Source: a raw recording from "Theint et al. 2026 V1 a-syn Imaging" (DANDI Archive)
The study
Lewy body dementias involve alpha-synuclein aggregates in cortical neurons and impaired visual perception. The authors inject primary visual cortex (V1) of Thy1-jRGECO1a mice with alpha-synuclein pre-formed fibrils, which seed aggregates, or a control solution, then image the awake mice through a cranial window over the following months.

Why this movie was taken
It is one of many recordings made to follow spontaneous and visually evoked activity after injection. This one is mouse 973, head-fixed before a black screen, 1 month after injection, 200 µm deep in V1; the file does not say which injection it had. No visual stimulus is shown. The red calcium indicator jRGECO1a brightens when neurons and their processes fire; it does not report aggregates. Left: fluorescence. Right: rise above each pixel's 30th percentile in the clip (dF/F, black 0% to white +80%), same field; faint flickering grain is photon noise. Pixels are 1.1 µm. The clip is 59.6 s, 150 frames 0.4 s apart, each averaging 4 raw frames (10 per second), excerpted from 3000. Frames were rigidly aligned and smoothed; motion in depth remains and bleaching is uncorrected, so brief events are blurred. Nobody chose the clip for its content; it may be uneventful.

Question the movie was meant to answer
What spontaneous activity, if any, do neurons and processes in this field show, where and when?

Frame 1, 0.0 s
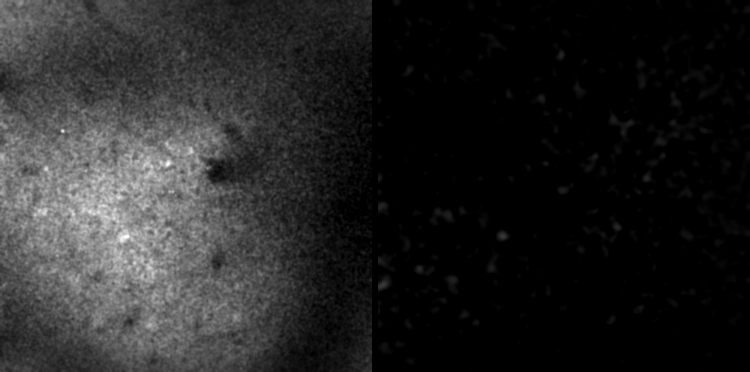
This is the upper cortex of an awake mouse, about 200 µm down in V1, probably layer 2/3, where pyramidal cell bodies sit in a dense felt of axons and dendrites (neuropil), including processes of layer 5 cells, which usually express the indicator more strongly in Thy1-jRGECO1a mice (PMC6181368). When one of these neurons spikes, voltage-gated channels admit calcium and jRGECO1a brightens within tens of milliseconds. In Thy1-jRGECO1a V1 it then falls by half in about 0.11-0.18 s (PMC6181368), so a cell that stops spiking can look dark one frame later. With only a black screen ahead, any activity should come from ongoing cortical drive, which in awake mice varies with behavioural state. Seeded alpha-synuclein could disturb that firing, but this mouse's injection is unknown and aggregates are not visible to this indicator.

At this moment the tissue is quiet: neuropil lies about 5% below its own baseline and few somata stand out. The dark gaps are probably blood vessels or their shadows. The clearest exception is a weak compact source beside a brighter spot in the raw fluorescence, perhaps a neuron with modest calcium elevation. Specks in the dim tissue are likely photon noise. One frame cannot separate firing from slight movement in depth.

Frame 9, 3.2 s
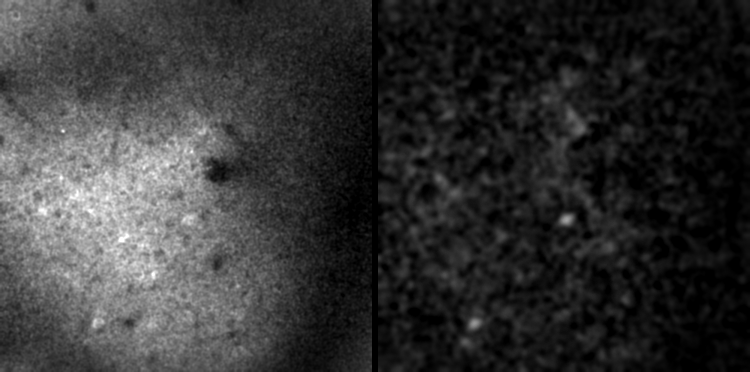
Individual pyramidal neurons are now firing in a sparse, shifting sequence rather than together. By 0.4 s two cell bodies flare as bright rings, the pattern expected when sensor fills the cytoplasm around a dark nucleus; both have largely faded by 1.2 s, as after a brief burst. A faint line of spots from the upper one could be its dendrite. A cell in the upper left, just below a tiny bright spot, glows at 1.2-1.6 s, one at the field's lower margin at 1.6-2.0 s, and a lower-left neuron climbs from 2.0 s to lead at 2.8 s. At 3.2 s the lower of the first pair is active again, more weakly, alongside a new central cell.

Because single cells change while adjacent ones do not, depth motion is an unlikely cause. The widespread rise of about 8% at 3.2 s could be neuropil input, but motion is not excluded. Sparse, asynchronous firing is typical of layer 2/3 in awake mice. The weak source of 0.0 s rises again at 2.8 s, beside the steady bright spot, whose own contrast does not change. It is probably a separate neuron.

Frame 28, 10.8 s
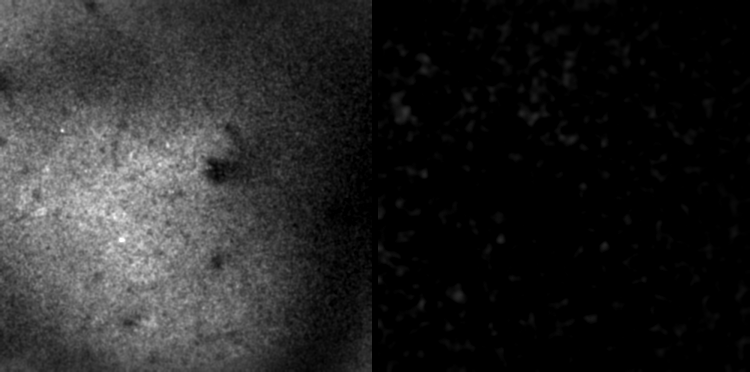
Sparse pyramidal firing continues, then gives way to a field-wide lull. Near the lower margin, a cell next to the one active at 3.2 s brightens at 4.4 s, along with a separate cell at the far left. At 5.6 s the lower-left neuron that fired at 2.8 s produces a stronger transient, over 80%, probably a burst of several spikes; it declines over about 1 s and has faded by 6.8 s. At 7.2 s other neurons are active together, including a bright cell roughly 30 µm away and a ring-shaped cell far to the upper left, over neuropil raised by about 7%. This could reflect shared input, though the overlap is modest. Two cells in the far upper left glow at 8.4 s, and the far-left cell of 4.4 s returns weakly at 8.8-9.6 s.

By 10.8 s no cell is clearly elevated and neuropil lies about 4-5% below baseline over most of the field. A drop in synaptic drive or arousal would explain this. The cellular texture looks softer, but the small bright spot and the dark profiles keep their contrast, so a large depth shift is unlikely. The spot's steadiness in a lull suggests fluorescence that does not follow calcium.

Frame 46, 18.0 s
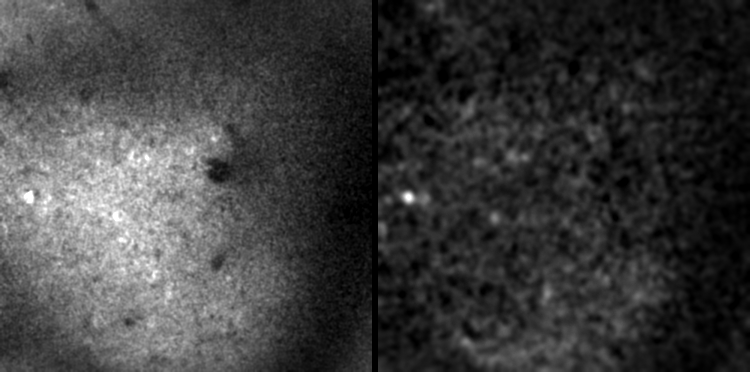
The lull first deepens, then sparse, asynchronous pyramidal firing resumes. At 11.2 s fluorescence is down by about 9-18% across the field and no soma is active. The dark gap dims in proportion while keeping its contrast, so reduced drive is plausible but a common brightness change is not excluded. One frame later two central neurons fire strongly, near +60%, while neuropil is still slightly low, so firing restarts before the shared signal does. At 12.0 s the lower-left neuron of 5.6 s flares again and has faded by 12.8 s.

The far-left neuron of 4.4 s fires at 13.6 s and declines slowly through 14.4 s, when a second left-hand cell is also active. It fires again from 17.2 s, is near its strongest at 17.6 s and is already weakening at 18.0 s, with a faint signal beside it. Its silence between the two episodes makes separate bursts likelier than one slow calcium decay.

Neuropil is raised at 13.2 s, low at 16.8 s and raised by 10-18% at 18.0 s, most clearly toward the lower right. Shared synaptic input varying with arousal could do this, with some depth motion possible.

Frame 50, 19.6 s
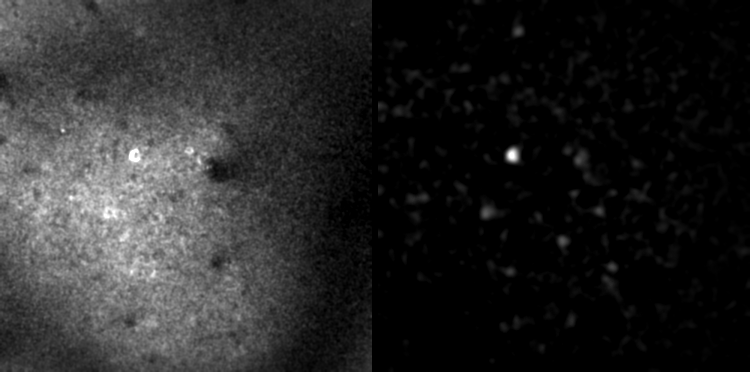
Many neurons now fire together in the clearest population event so far, a break from the asynchronous pattern. At 18.4 s roughly ten somata brighten within one frame, on neuropil that had begun rising a frame earlier, while the far-left cell wanes after firing since 17.2 s. The vessel-like gap brightens by a similar fraction, about 19% against 24% in neuropil beside it, as scattered neuropil light or a common brightness change would both produce. The somata rise well above their own surroundings, so their firing is the more secure part. Shared synaptic input would explain it; a movement-linked volley is a guess, since most V1 excitatory neurons respond little to running in darkness (PMC5030095).

The cells then diverge. An upper-left soma peaks only at 18.8 s. Most cells are down by 19.2 s, but one central neuron stays intense through 19.6 s, probably because it kept spiking after its neighbours stopped; calcium and sensor decay alone would have erased it. A weaker neuron below it has faded by then. A faint line at 18.8 s near another active cell may be a dendrite.

By 19.6 s neuropil is slightly below baseline. Reduced input is the simplest reading; the dark profiles keep their contrast, so a large depth shift is unlikely.

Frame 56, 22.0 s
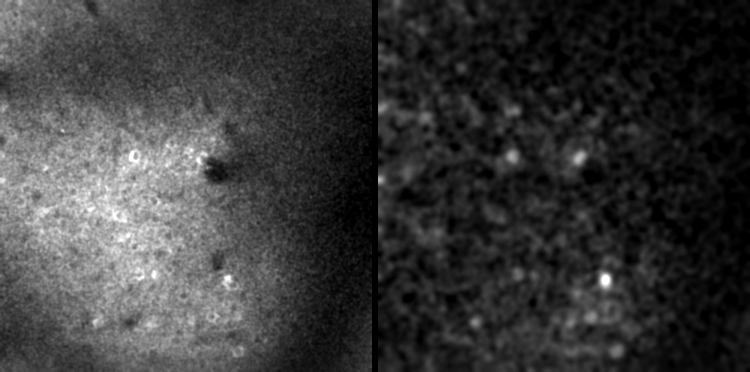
The local network passes through a deeper lull and then re-engages, while one pyramidal neuron outlasts the population event. Neuropil sinks to about 15% below baseline over the lower field at 20.4-20.8 s, yet the central neuron is still strongly elevated at 20.4 s, joined briefly by the small neighbour that fired with this area at 11.6 s. It probably kept firing, because calcium clearance alone should be faster. It weakens at 20.8 s, is nearly gone at 21.2 s and returns at 21.6 s, consistent with a pause and a new burst.

Other neurons take over: a far-left soma and a lower-left one at 21.2 s, then a cell below the smaller dark profile, which strengthens through 21.6 s to dominate at 22.0 s. A neuron beside the large vessel-like gap is also active by then, with several weaker cells toward the lower margin.

Neuropil recovers first toward the upper left, already at baseline at 20.8 s while the lower field is at its lowest, then across the field by 21.6-22.0 s. Returning synaptic drive fits. The graded recovery could also include tilt of the tissue, although the vessel-like profiles and steady bright spots keep their contrast.

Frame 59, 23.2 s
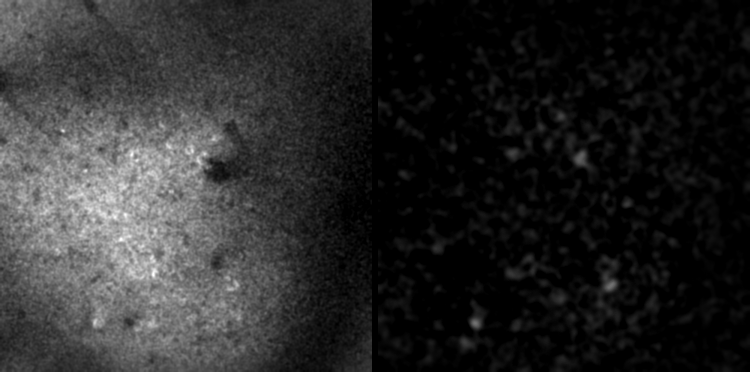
A small set of pyramidal neurons keeps firing after the shared rise in neuropil has passed, then most of their signal drops. Neuropil has already fallen by 22.4 s, yet the ring-shaped neuron that outlasted the population event strengthens and stays bright through 22.8 s. The cell beside the large vessel-like gap weakens and then recovers, and a lower central soma climbs from 22.0 to 22.8 s, so these neurons follow separate time courses. Below the smaller dark profile, the compact source that dominated at 22.0 s fades while signal shifts to an adjoining ring, probably a second neuron whose activity overlapped with the first.

By 23.2 s the ring-shaped neuron has lost about two thirds of its signal, while the cell beside the gap, the ring below the smaller profile and one lower-left cell remain modestly elevated. A two-thirds fall in 0.4 s is what clearance allows once spiking stops, since Thy1-jRGECO1a signal halves in under 0.2 s in V1 (PMC6181368). Neuropil is near baseline rather than deeply depressed, so this looks like bursts ending, with slight depth motion possible.

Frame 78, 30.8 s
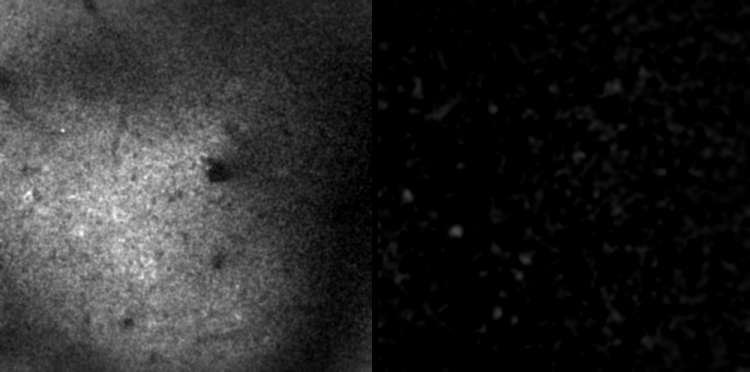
Pyramidal firing stays sparse and passes from cell to cell, while the neuropil rises and falls around it. By 24.4 s neuropil is raised again by 4-7% and several somata are modestly active, including the ring-shaped neuron below the smaller dark profile. By 25.6 s that support is gone and a lower-left soma stands out. At 26.8-27.2 s the main active cell lies at the upper margin, and at 28.0 s the cell beside the large gap fires.

At 28.4 s neuropil rises again, mainly on the left, and one central soma dominates, probably after a spike burst. One frame later both are down and neuropil is 5-9% below baseline. At 29.6 s a compact source between the two dark profiles lights up, and as it fades a lower-central neuron takes over, rising from 30.0 s to about +70% at 30.4 s. Both act against flat neuropil, so strong local activity does not require a shared rise.

By 30.8 s the lower-central neuron has mostly faded and only a few weak cells remain, chiefly on the left. Lower synaptic drive would explain this, though a small change in focus is not excluded.

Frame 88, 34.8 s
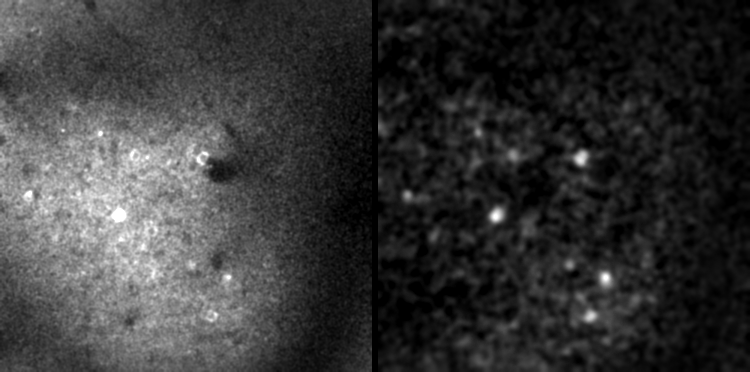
Pyramidal neurons fire a few at a time for about three seconds, then several join a second population event. A left-central soma, weakly active at 30.8 s, strengthens at 31.2 s alongside a central cell, dips at 31.6 s and flares higher at 32.0 s, probably with a fresh spike burst. At 32.4 s neuropil rises by about 9% across the field for one frame, and a neuron above the large gap fires strongly, fading over the next frame. Neuropil then sinks below baseline by 33.2 s. The far-left neuron fires strongly at 34.0-34.4 s, at first while neuropil across the lower field is about 6% below baseline.

By 34.8 s that cell is fading, and a central neuron, one beside the large vessel-like gap and two toward the lower right are strongly active, with weaker cells and neuropil raised by 5-15% around them. Shared synaptic drive would explain this recruitment. The far-left cell also fired from about 1 s before the 18.4 s event, but two coincidences do not show that it leads, and it fired alone at 13.6 s.

The dark profiles keep their outline and contrast, so the synchrony is unlikely to come only from a shift in depth.

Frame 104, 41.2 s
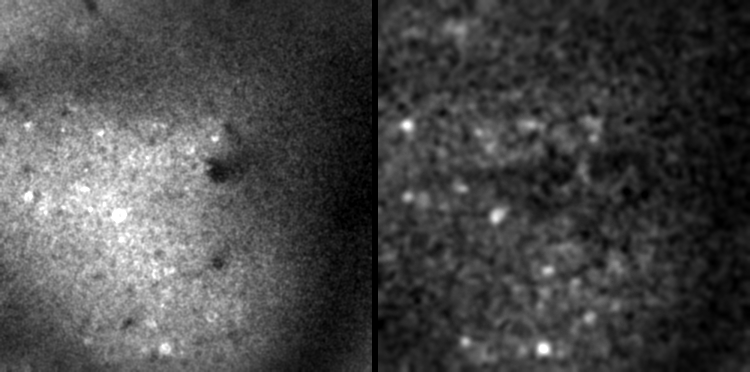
The population event breaks up into individual firing, then gathers again. The central neuron stays at or beyond +80% through 36.0 s amid raised neuropil, then weakens from 36.4 s, as after sustained spiking. Active sets alternate within single frames. A lower-right ring-shaped neuron peaks at 36.0 and 37.6 s, just when the far-left cell is dark, and the far-left cell returns at 36.4 and 38.0 s. The cell beside the large gap shows at 34.8, 36.8 and more weakly at 37.6 s but not at 36.0 s, when the ring below the smaller dark profile replaces its compact neighbour. Fast alternate bursting could do this. Two cell sets at slightly different depths could too, since the fine texture between cells differs from earlier through this stretch.

By 39.2-39.6 s neuropil is near baseline and most rings are lost, yet the far-left neuron stays strongly active through 40.8 s, probably spiking repeatedly. At 40.8 s a new population event begins, with neuropil raised by about 15% and several somata firing, led by a central pair. At 41.2 s the far-left cell weakens as a different set brightens, including the central neuron, a lower-margin cell and another far-left cell. Renewed synaptic drive would explain this. Far-left activity again precedes a wider rise, but it had already lasted some 3 s.

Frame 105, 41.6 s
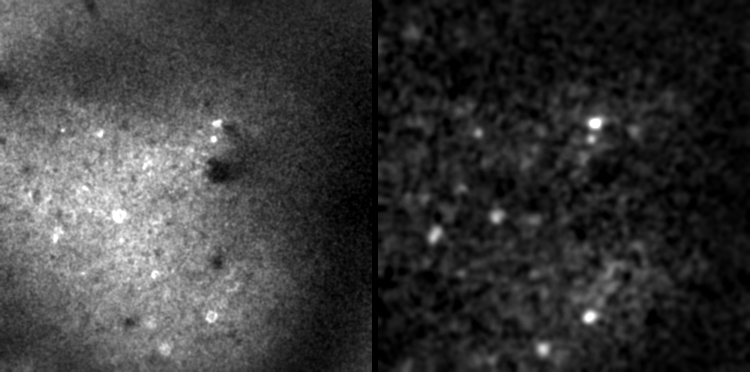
Activity shifts to a different set of pyramidal neurons within 0.4 s, while the broad neuropil rise of 41.2 s falls by about half. A neuron above the large vessel-like gap, some 55 µm from it, becomes the strongest in the movie so far, exceeding +120%. A smaller spot between it and the gap is also bright, but that spot has been raised for most of the time since about 36 s, so it is not part of this burst and may be another cell or a process. The ring-shaped soma toward the lower right, last strong at 37.6 s, brightens sharply again, and a left-central source appears. New spike bursts would explain these rises. The central neuron keeps its contrast and the lower-margin cell dims, as expected while calcium clears after earlier firing.

The two far-left cells almost vanish. Thy1-jRGECO1a halves in under 0.2 s in V1 (PMC6181368), so ended spiking is enough to explain that. The far-left cell going dark as the lower-right ring peaks repeats the swap of 36.0 and 37.6 s, so a small focal shift may add to it. Neuropil remains raised by about 7-11% over most of the field and 16% toward the lower right, so shared drive is fading rather than gone.

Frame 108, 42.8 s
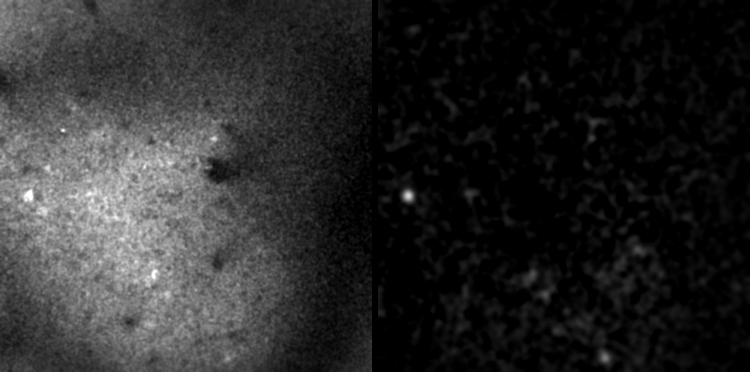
The population activity winds down in stages, and by 42.8 s one far-left pyramidal neuron is almost alone. At 42.0 s the central, left-central, lower-right and lower-margin cells all dim together, a decline that fits calcium clearance after spiking stops. The neuron above the large vessel-like gap stays bright for one more frame, probably from later spikes, and then fades. The small spot below it dims less steeply, so it is probably a separate source.

The far-left neuron reappears at 42.0 s and persists through 42.8 s. A lower-central neuron flares at 42.4 s and is nearly gone 0.4 s later. Such a one-frame event is what a single short burst should look like here, given the indicator's half-decay of 0.11-0.18 s in this kind of mouse (PMC6181368).

By 42.8 s neuropil is back at baseline, with 2-4% remaining toward the lower field, and most rings are lost. Reduced drive explains this most simply, because the dark profiles and steady bright spots keep their contrast. As at 39.2 s, the far-left cell outlasts the others, which suggests that much of its firing is independent of the shared drive.

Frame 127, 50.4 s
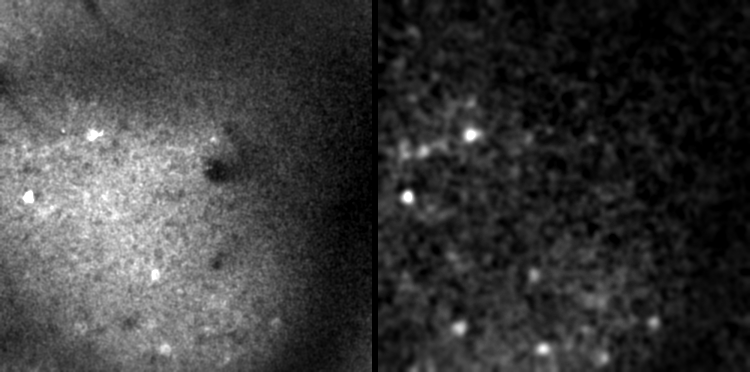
Sparse firing around one persistent neuron gives way to another population event. The far-left pyramidal neuron falls by 43.6 s, is strongly active at 44.0-44.8 s, weaker at 45.2 s while a neighbour flares, then active again through 46.4 s and at 48.0-48.4 s, with clear pauses at 47.2-47.6 and 49.2-49.6 s. These are probably repeated spike bursts. At 47.2 s a lower-left soma fires on its own. Neuropil climbs from slightly below baseline at 44.4 s to a mild, broad rise of 5-11% at 48.0 s with few active somata, so this shared input apparently recruits little firing.

At 49.2 s the far-left cell and nearly all others are dark. It fires again at 50.0 s together with a lower-left cell, and by 50.4 s a strong upper-left soma, several neurons toward the lower margin and neuropil raised by 8-17% have joined. A beaded trail running left below the upper-left soma may be an active dendrite or axon, or a row of separate sources. Renewed synaptic drive fits.

The far-left cell thus again precedes a population event, here by one frame and with company. It also fired at 44.0-46.4 s with no event following, so its lead is not specific.

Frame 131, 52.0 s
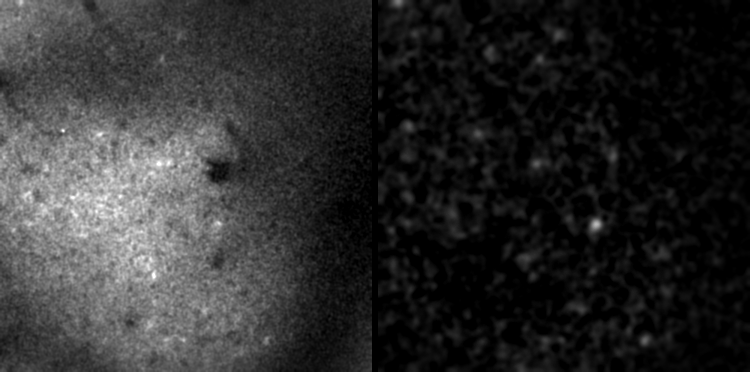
The population event breaks up cell by cell, and by 52.0 s most of the field is near baseline. The far-left neuron dims at 50.8 s and is weak by 51.2 s, while the upper-left soma peaks at 50.8 s and declines over more than 1 s, so they probably stopped spiking at different times. A lower-central pair is modestly active beneath a faint trail that could be a dendrite. The bright lower-margin cell lasts through 51.2 s and then loses about two thirds of its signal in 0.4 s. That is within reach of calcium clearance, since this indicator halves in under 0.2 s in Thy1 mice (PMC6181368), so depth motion is not needed to explain it.

At 51.2 s a separate soma flares on the beaded trail noted at 50.4 s, the same upper-left cell that glowed at 1.2-1.6 s. The trail may belong to this cell or include several sources, rather than being the upper-left neuron's process.

At 51.6 s a compact source between the two dark profiles fires strongly, near +90%, while neuropil is still raised by about 10%, then fades as neuropil falls. It lies some 15 µm from the source active there at 29.6 s, so it is probably a neighbouring cell.

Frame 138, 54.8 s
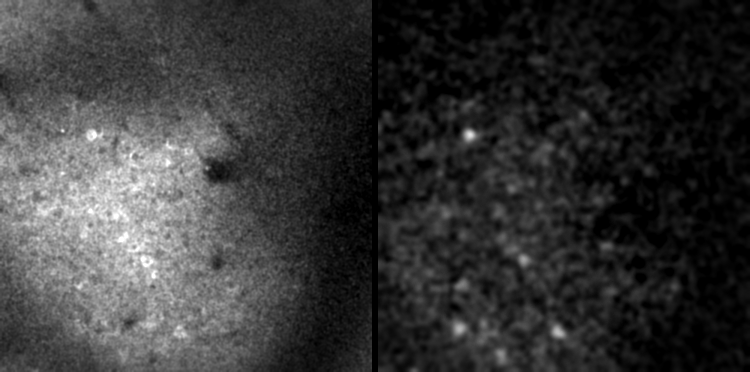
Pyramidal firing resumes against modest neuropil, and a broad neuropil rise follows only later. The source between the dark profiles is gone by 52.4 s, when the cell beside the large gap is active. A left-hand neuron then strengthens through 52.8 s, joined by a lower-left soma. At 53.2 s a neuron beside the lowest dark profile gives the strongest transient of this stretch, near +90%, and has halved by the next frame, as after one short burst. By 53.6 s the left-hand cells are dark and a new group is active, led by an upper-left soma that is at or above +70% by 53.6 s, stays near its peak at 54.0 s and is still bright at 54.8 s, probably from repeated spiking. The cell just below it dims over two frames, as expected while calcium clears.

A cell above the large gap shows at 53.6 and 54.4 s but not at 54.0 s, when a different central ring appears and neuropil sinks to baseline. This could be alternating bursts or a brief, small depth shift; the upper-left soma spans it, so its activity is more secure.

By 54.8 s neuropil is raised by 10-16% over the left and centre, with two lower-margin somata and a lower-central ring active. Renewed shared synaptic drive is plausible.

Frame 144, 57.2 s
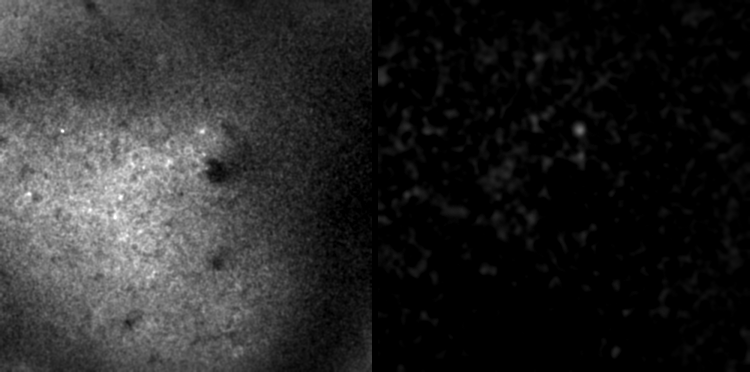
The shared neuropil rise peaks and breaks into single-cell firing, then the field falls briefly below baseline. At 55.2 s neuropil brightens by about 20% over the left and lower field as a lower-margin soma strengthens, while the upper-left neuron dims, so renewed synaptic drive does not sustain every cell. Neuropil halves by 55.6 s, just as a central neuron flares, probably with a spike burst. The far-left neuron joins at 56.0 s and peaks at 56.4 s, when neuropil is only mildly raised and few other somata are active, supporting largely independent firing.

The central neuron fades at 56.4 s and returns as a weaker ring at 56.8 s, when the far-left cell has lost more than half its signal. Calcium clearance is fast enough for both changes in this indicator, which halves in under 0.2 s in V1 (PMC6181368), but the alternation could also include a small focal shift.

By 57.2 s only a compact source above the large gap stands out. Neuropil is at baseline over the upper and central field and about 6% below it in the lower field, a shallower lull than those at 11.2 and 20.8 s. The steady bright spots and dark profiles keep their contrast, so reduced drive is the simpler reading.

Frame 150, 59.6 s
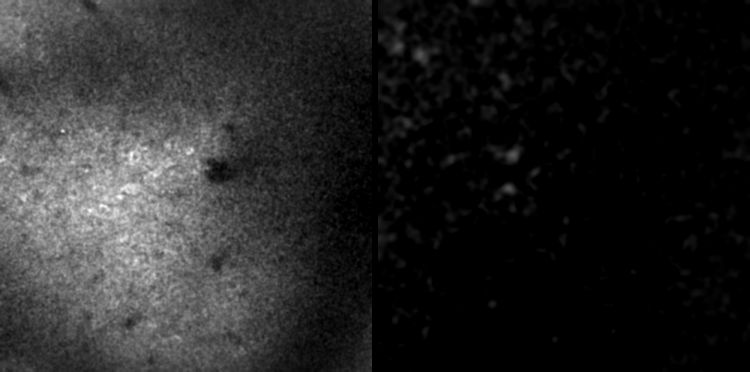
Sparse pyramidal firing continues to the end of the clip over neuropil that stays near baseline. At 57.6 s a central ring-shaped neuron brightens above two weaker sources, then is weaker at 58.0 s. By then a lower-left soma fires strongly within locally raised neuropil and stays bright at 58.4 s, probably after a spike burst, as a cell near the large gap and several weaker neurons join.

All of them vanish by 58.8 s. Calcium clearance could do this once spiking stops, since this indicator halves in under 0.2 s in Thy1 mice (PMC6181368), and a tiny steady spot in the upper left keeps its contrast, which argues against a large depth shift there. At 59.2 s signal rises by 2-7% across the field for one frame, with few active somata and one short, elongated source on the left, perhaps a process. Unlike the cell-rich 18.4 s event, this small rise is not recruitment of somata; subthreshold input, motion or a brightness change could all produce it.

By 59.6 s two central somata are weakly elevated. Upper-left neuropil is near baseline while the lower field is about 7-8% below it, so drive may have dropped there, but tilt is not excluded and the silence is not secure.

